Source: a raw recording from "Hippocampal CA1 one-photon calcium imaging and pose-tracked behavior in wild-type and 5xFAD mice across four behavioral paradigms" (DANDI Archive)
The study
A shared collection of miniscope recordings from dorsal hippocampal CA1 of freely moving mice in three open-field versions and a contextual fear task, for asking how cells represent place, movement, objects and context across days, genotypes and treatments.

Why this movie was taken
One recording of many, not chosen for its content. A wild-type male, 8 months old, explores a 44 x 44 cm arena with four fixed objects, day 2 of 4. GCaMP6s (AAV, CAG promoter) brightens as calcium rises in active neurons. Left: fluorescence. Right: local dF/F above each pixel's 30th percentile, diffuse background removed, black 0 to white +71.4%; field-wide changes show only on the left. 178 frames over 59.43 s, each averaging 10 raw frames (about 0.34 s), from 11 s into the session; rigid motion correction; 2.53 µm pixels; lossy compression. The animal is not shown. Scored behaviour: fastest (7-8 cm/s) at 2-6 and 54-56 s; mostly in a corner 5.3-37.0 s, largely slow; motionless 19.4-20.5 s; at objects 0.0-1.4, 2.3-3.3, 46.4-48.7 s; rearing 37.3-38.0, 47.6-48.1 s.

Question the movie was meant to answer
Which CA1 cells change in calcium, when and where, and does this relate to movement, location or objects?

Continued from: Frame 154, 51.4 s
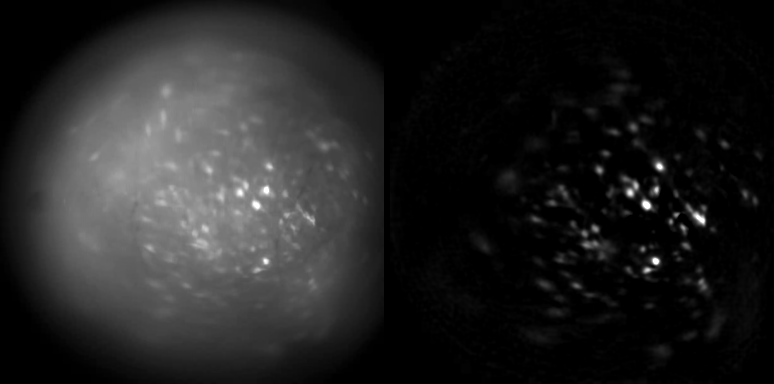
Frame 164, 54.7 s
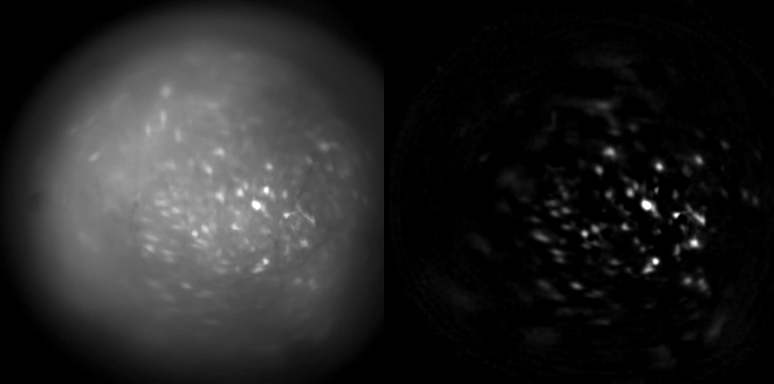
CA1 hands activity to a new, scattered set of cells around the start of the fast run (54 s), while the lower dominant cell keeps firing. A soma just below the oblique streak emerges by 53.1 s and a signal above the central group, faint until then, strengthens to 53.7 s and beyond. A compact cell by the streak's inner end also brightens by 53.7 s, with thin branches nearby that may be its dendrites. These onsets precede the scored fast bout, so peak speed did not trigger them, although acceleration, turning or changing position could. A further soma near the edge becomes clear only at 54.7 s, during the run.

The dominant cell gains a short process on its outer side from 53.1 s, as renewed bursting could produce by admitting calcium into a dendrite, unless an adjoining cell has joined. The soma above the former pair, the streak and the local glow fade over seconds, consistent with reduced firing and slow calcium clearance. Soft signals at the far margin strengthen by 53.7 s, probably deeper cells or neuropil. At the lower edge of the better-focused half a broad, dim signal has also returned and creeps along the margin at roughly 10 µm/s. A similar one passed there during the early corner stay, which favours a recurring travelling calcium event over a focus shift.

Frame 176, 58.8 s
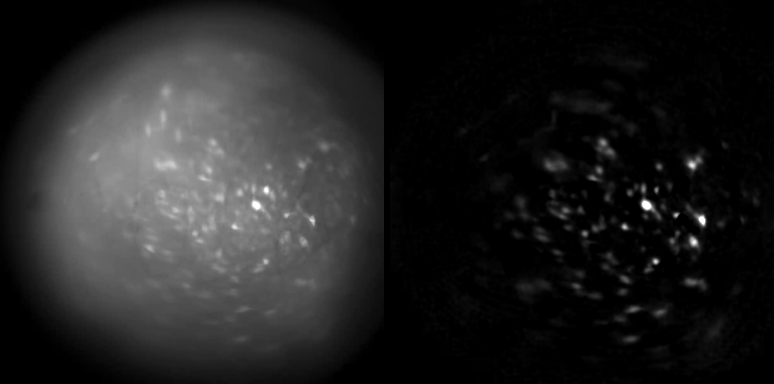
CA1 hands activity to new cells as the fast run ends (56 s) and the mouse enters the centre zone (56.9 s), while the lower dominant cell stays bright through running and slowing, so its firing is not tied to one speed. An elongated cell at the lower margin appears by 56.7 s, as another joins beside the fading soma above the central group. A soft, probably deeper cell on the sparser side builds from 57.4 s, and a second lower-margin cell follows by 58.1 s.

The outer end of the oblique streak re-brightens from 57.4 s and is very bright by 58.8 s while the rest stays dimmer, which strengthens its reading as a soma with a dendrite. It first fired at an object by the wall and now fires in the centre zone, so neither object contact nor that one place explains it. An edge soma intensifies by 58.1 s with a thin process, probably a dendrite admitting calcium during a burst. The soma below the streak dims, then rebounds at 58.4-58.8 s, implying renewed spiking.

These staggered onsets follow centre entry and so fit changing position, but slowing coincides. Across the minute, ensembles change during both movement and the corner stay; assigning place or object coding needs repeated visits.

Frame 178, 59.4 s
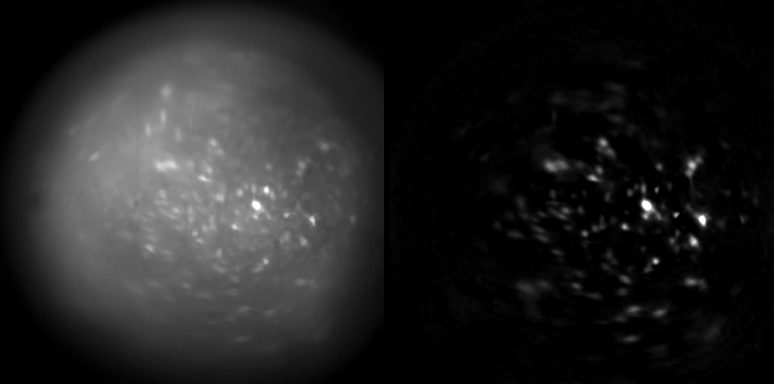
CA1 largely holds its ensemble over the last 0.6 s, with a few cells still rising. A soma on the far side of the central group, rising since about 58.4 s, and the soft cell on the sparser side both strengthen to 59.4 s. Beside the edge soma, a smaller swelling and a thin process running toward the end of the oblique streak brighten from 59.1 to 59.4 s, while the soma itself dims slightly. If one cell owns all of these, calcium is rising in a proximal dendrite just as the soma passes its peak, perhaps through local synaptic or dendritic-spike entry. Simple back-propagation with faster dendritic clearance would not predict that order. A separate soma fired at the place of the swelling near 38 s, so a neighbouring cell with its own neurite is the likelier source.

A small spot also joins just below the dominant cell by 59.1 s and persists, probably a neighbouring soma or a dendrite. The dominant cell and the outer end of the streak stay very bright; over so short a time slow calcium clearance and clipping would look like continued spiking. The soma below the streak dims a little after its rebound, suggesting a brief burst. The mouse remains slow in the centre zone and nothing else is scored, so these changes add no evidence for place, movement or object coding.

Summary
In dorsal CA1, excitatory input and local inhibition keep a changing subset of pyramidal cells active, and GCaMP6s turns their bursts into calcium signals that here outlast the spikes by many seconds: isolated transients halve in about 5 s, so a bright cell is not necessarily still firing. Several dozen somata were already active at 0.0 s, at an object. Cells then took over in staggered order during the run to the corner (2-7 s), and turnover continued there. Edge cells were bright in the early stay, clearly so at 16.1 s, then faded at different times; one of them returned at 33.2 s. Recruitment was uneven: it was lowest in the slow middle of the stay, including the motionless second, and highest near 12 s, at 35 s, at 38 s around corner departure, centre entry and rearing, and near 47 s at an object. Even then only about a tenth of the cells rose together, so there was no sheet-wide surge. The diffuse glow was about a tenth lower mid-stay and recovered on departure. Separately, a broad calcium signal about 150 µm wide travelled through the cell-poor edge from about 11 to 35 s, at nearly 10 µm/s. One central cell stayed bright from 35.6 to 59.4 s.

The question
Partly answered. The movie shows which cells change and when: compare the edge cells at 16.1 and 33.9 s, the central pair at 47.7 s and the surviving member at 59.4 s. It does not establish why. The edge cells fit corner-related firing, but slow behaviour and slow decay fit too. Two cells rose at both exits from the corner zone (30 and 37.5 s), about as many as chance gives. One object was visited twice (2.3-3.3 and 46.4-48.7 s), and only one cell rose on both visits, again no more than chance. A soma that rose before contact at 46.0 s fired again at 51 s away from the object, and the streak's bright end fired both at the object and in the centre. The long-bright cell is tied to no single speed or place. Diffuse fluorescence was moderately higher when the mouse moved faster, but one minute is too short to call this coupling. Assigning place, speed or object coding needs the whole tracked session.

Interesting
1. The travelling edge signal matches the size and speed of calcium microwaves reported after strong viral indicator expression in CA1 (200-300 µm, 5-25 µm/s) [PMC11265795]. Similar patches recurred in this mouse on day 4, but not in clips from three other mice. The wave is well supported; whether it is that artefact, a glial wave or deeper activity is not known. Indicator level, glial markers and sparser expression would help.

2. Calcium decays were slow in this mouse on both days (median half-time 4.4-4.7 s, against 1.8-2.8 s in three others), perhaps because abundant indicator buffers calcium. The cell lit for 24 s held its level for several half-times, so it must have kept spiking; it could be an interneuron, a pyramidal cell with a broad field or an overfilled, unhealthy cell. Clipping hides rate changes and cell type is a guess.

3. Recruitment clustered more than chance, most strongly at about 38 s when the mouse left the corner, and not during immobility. This favours changes of place, posture or arousal over ripples as the main driver, with moderate confidence. More departures and field recording would test it.

